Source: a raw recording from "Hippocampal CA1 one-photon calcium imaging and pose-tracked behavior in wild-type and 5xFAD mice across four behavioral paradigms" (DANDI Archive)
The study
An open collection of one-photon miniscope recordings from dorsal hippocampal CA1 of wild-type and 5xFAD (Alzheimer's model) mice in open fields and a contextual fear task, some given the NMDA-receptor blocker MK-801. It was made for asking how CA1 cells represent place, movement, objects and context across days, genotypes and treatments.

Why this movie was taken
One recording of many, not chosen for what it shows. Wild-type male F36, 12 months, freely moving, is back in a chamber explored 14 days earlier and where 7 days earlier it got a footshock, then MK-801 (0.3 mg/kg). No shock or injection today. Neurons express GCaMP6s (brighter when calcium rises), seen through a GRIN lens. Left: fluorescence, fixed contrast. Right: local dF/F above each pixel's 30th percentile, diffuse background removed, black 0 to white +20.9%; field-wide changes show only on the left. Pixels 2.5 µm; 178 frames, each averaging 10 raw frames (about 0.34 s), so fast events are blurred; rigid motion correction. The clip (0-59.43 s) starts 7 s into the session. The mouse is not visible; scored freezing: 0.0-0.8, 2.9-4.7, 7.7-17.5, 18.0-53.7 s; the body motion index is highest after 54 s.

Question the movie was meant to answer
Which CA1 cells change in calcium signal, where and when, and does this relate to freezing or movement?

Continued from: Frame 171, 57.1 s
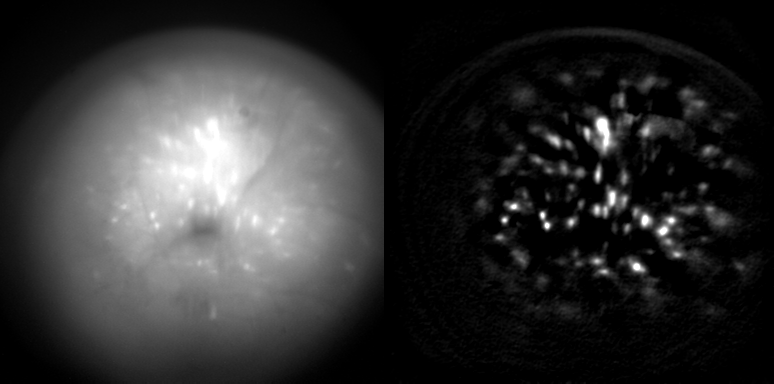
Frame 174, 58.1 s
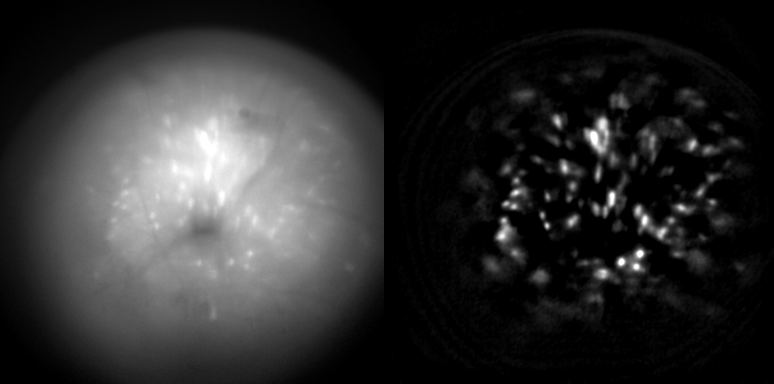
CA1 recruits across the field in one step at 57.4 s, the broadest of the clip so far, as body motion stays in its highest range. About a tenth of all the sites that light up in this minute brighten within that frame, including neighbours of the somata around the dark zone and several flank-cluster cells. Shared movement-linked drive is a plausible cause; the cells stay registered sideways, but a small focus change during vigorous movement could add to it.

Below the dark zone a compact ensemble also builds. The soma that rose there at 56.4 s is joined by a neighbour at 57.4 s and another by 57.8 s. All three hold at 58.1 s and appear as discrete spots in raw fluorescence, so bursts are likely, perhaps as the mouse moves through a place field, though its position is unknown. The paired somata on both sides of the dark zone fade as calcium clears. The main source just above the zone peaks at 57.4 s and stays lit, which strengthens the case for real activity. In the column, the top source declines, then its close neighbour climbs to saturation by 58.1 s, as the surrounding raw glow shrinks. The flank cluster gains several small sources and a broader, hazier patch, probably mixing firing with out-of-focus calcium.

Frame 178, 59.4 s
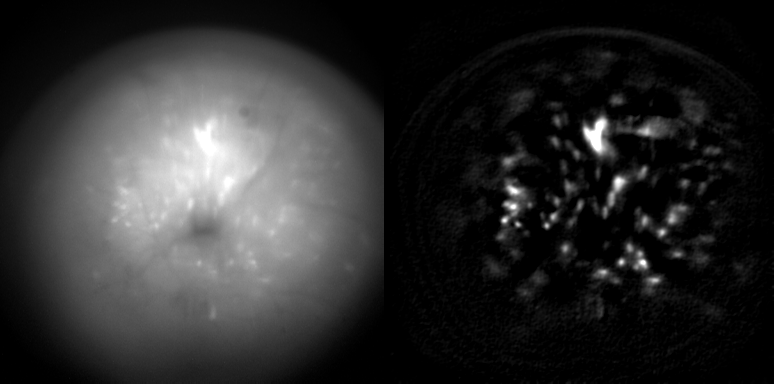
CA1 sustains strong activity in the column above the dark zone while renewing its other ensembles, with body motion still high. The source that rose at 58.1 s saturates dF/F over the next two frames, and the adjoining one brightens with it. By 59.1 s they form a fused V that stays lit, also in raw fluorescence, so repeated spiking in two neighbouring cells is likely.

Flank-cluster somata brighten by 58.8 s as its hazier lower part fades. Below the dark zone the original trio dims, one cell farther out rises from 58.4 s, and a close neighbour joins at 59.1 s, supporting stepwise recruitment. A source above the zone's edge jumps at 59.4 s. The band beside the dark patch vanishes and returns as that shadow slides.

Cells turned over during freezing and movement alike, so immobility did not silence CA1, but the amount of activity differs strongly. Sources above about 8% dF/F average 34 per frame from 55 s on, against 5-7 between 30 and 50 s of the long freeze, and fresh rises come about nine times as often. Raw fluorescence follows the same course. What drives each set remains unresolved.

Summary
CA1 pyramidal cells fire in sparse, changing combinations, and GCaMP6s turns their spiking, especially bursts, into calcium signals that outlast it by a second or more. Over this minute CA1 kept replacing one active set with another, while the total amount of activity fell through freezing and rose steeply with movement. Many cells were lit at 0.0 s, and new sets appeared around the early freeze boundaries (3.4-3.7, 5.4 and 7.4-7.7 s). Recruitment continued within the third freeze (flank cluster, 8.4 and 14.8-15.4 s).

In the long fourth freeze, activity thinned to a few strong cells, such as the flank-cluster soma from 20.5 s and the lateral soma saturated from 34.6 to about 39 s, with modest broader spells between. Sources above about 8% dF/F fell from about 29 per frame before 7.7 s to 5-7 at 30-50 s. Fresh firing at 50.4-53.4 s preceded the scored end of freezing. From 54.1 s, as body motion peaked, ensembles followed in the lateral group, flank cluster, below the dark zone and in the column above it, averaging 34 sources after 55 s. Ripples, theta and place input are candidate drives, none measured here. The dark patch is a shadow that slides over cells which stay registered to about one pixel, so its changes do not explain the changes in cells.

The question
Largely answered at the level of the population, only partly for single cells. The movie shows which cells change and when: compare the flank cluster at 8.4 s, the lateral soma at 36.3 s, the lateral group and the cell beside the dark zone at 54.1 s, and the column and the cells below the dark zone at 59.4 s. In 2 s steps, the number of active sources and the raw fluorescence both follow the body motion index closely (rank correlation about 0.9). Fresh rises came at about 1 per second in the middle of the long freeze and about 12 per second after it ended.

Scored freezing alone predicts less: activity stayed high in the short 2.9-4.7 s freeze, declined gradually after 7.7 s, and rose again at 50-53.7 s, when small movements had resumed. Cells also brightened seconds into immobility, so freezing did not silence CA1. With one long freeze and one vigorous movement period, slow drift and movement cannot be fully separated. In three fear-test clips from other mice the link between raw fluorescence and motion was moderate (0.67), weak (0.39) or absent (-0.17). Unknown position and 0.34 s averaging prevent linking individual cells to place or memory.

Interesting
1. Single cells stayed bright for seconds during freezing: the flank-cluster soma at 20.5-24.8 s, then again at 28.5 s, and the lateral soma from 34.6 s, still lit at 44.0 s. Prolonged spiking is fairly likely; coding of the place or context where the mouse froze is a guess. Full-rate traces with position, and repeated freezes at different places, would test it, with field recordings to detect ripples.

2. New cells rose at 50.4-53.4 s, before freezing was scored as ending, while the body motion index rose from about 2 to 16. In head-fixed mice, small movements during immobility go with more theta, fewer ripples and stronger place-cell firing in the field [PMC13400744], so arousal with slight movement is a reasonable guess; confidence is low from one event. Aligning many freeze endings to fine motion tracking, against shuffled times, would test it.

3. The lower-edge and lateral-edge cells faded along nearly the same smooth curve, almost vanished from dF/F by 36.3 s and did not recover with movement; the lower one remained visible in raw fluorescence. That favours a shared slow cause, such as bleaching or settling focus, over separate firing, though slowly falling tonic activity, perhaps in interneurons, is not excluded. Longer recordings, a calcium-insensitive second fluorophore and cell-type labelling would help.

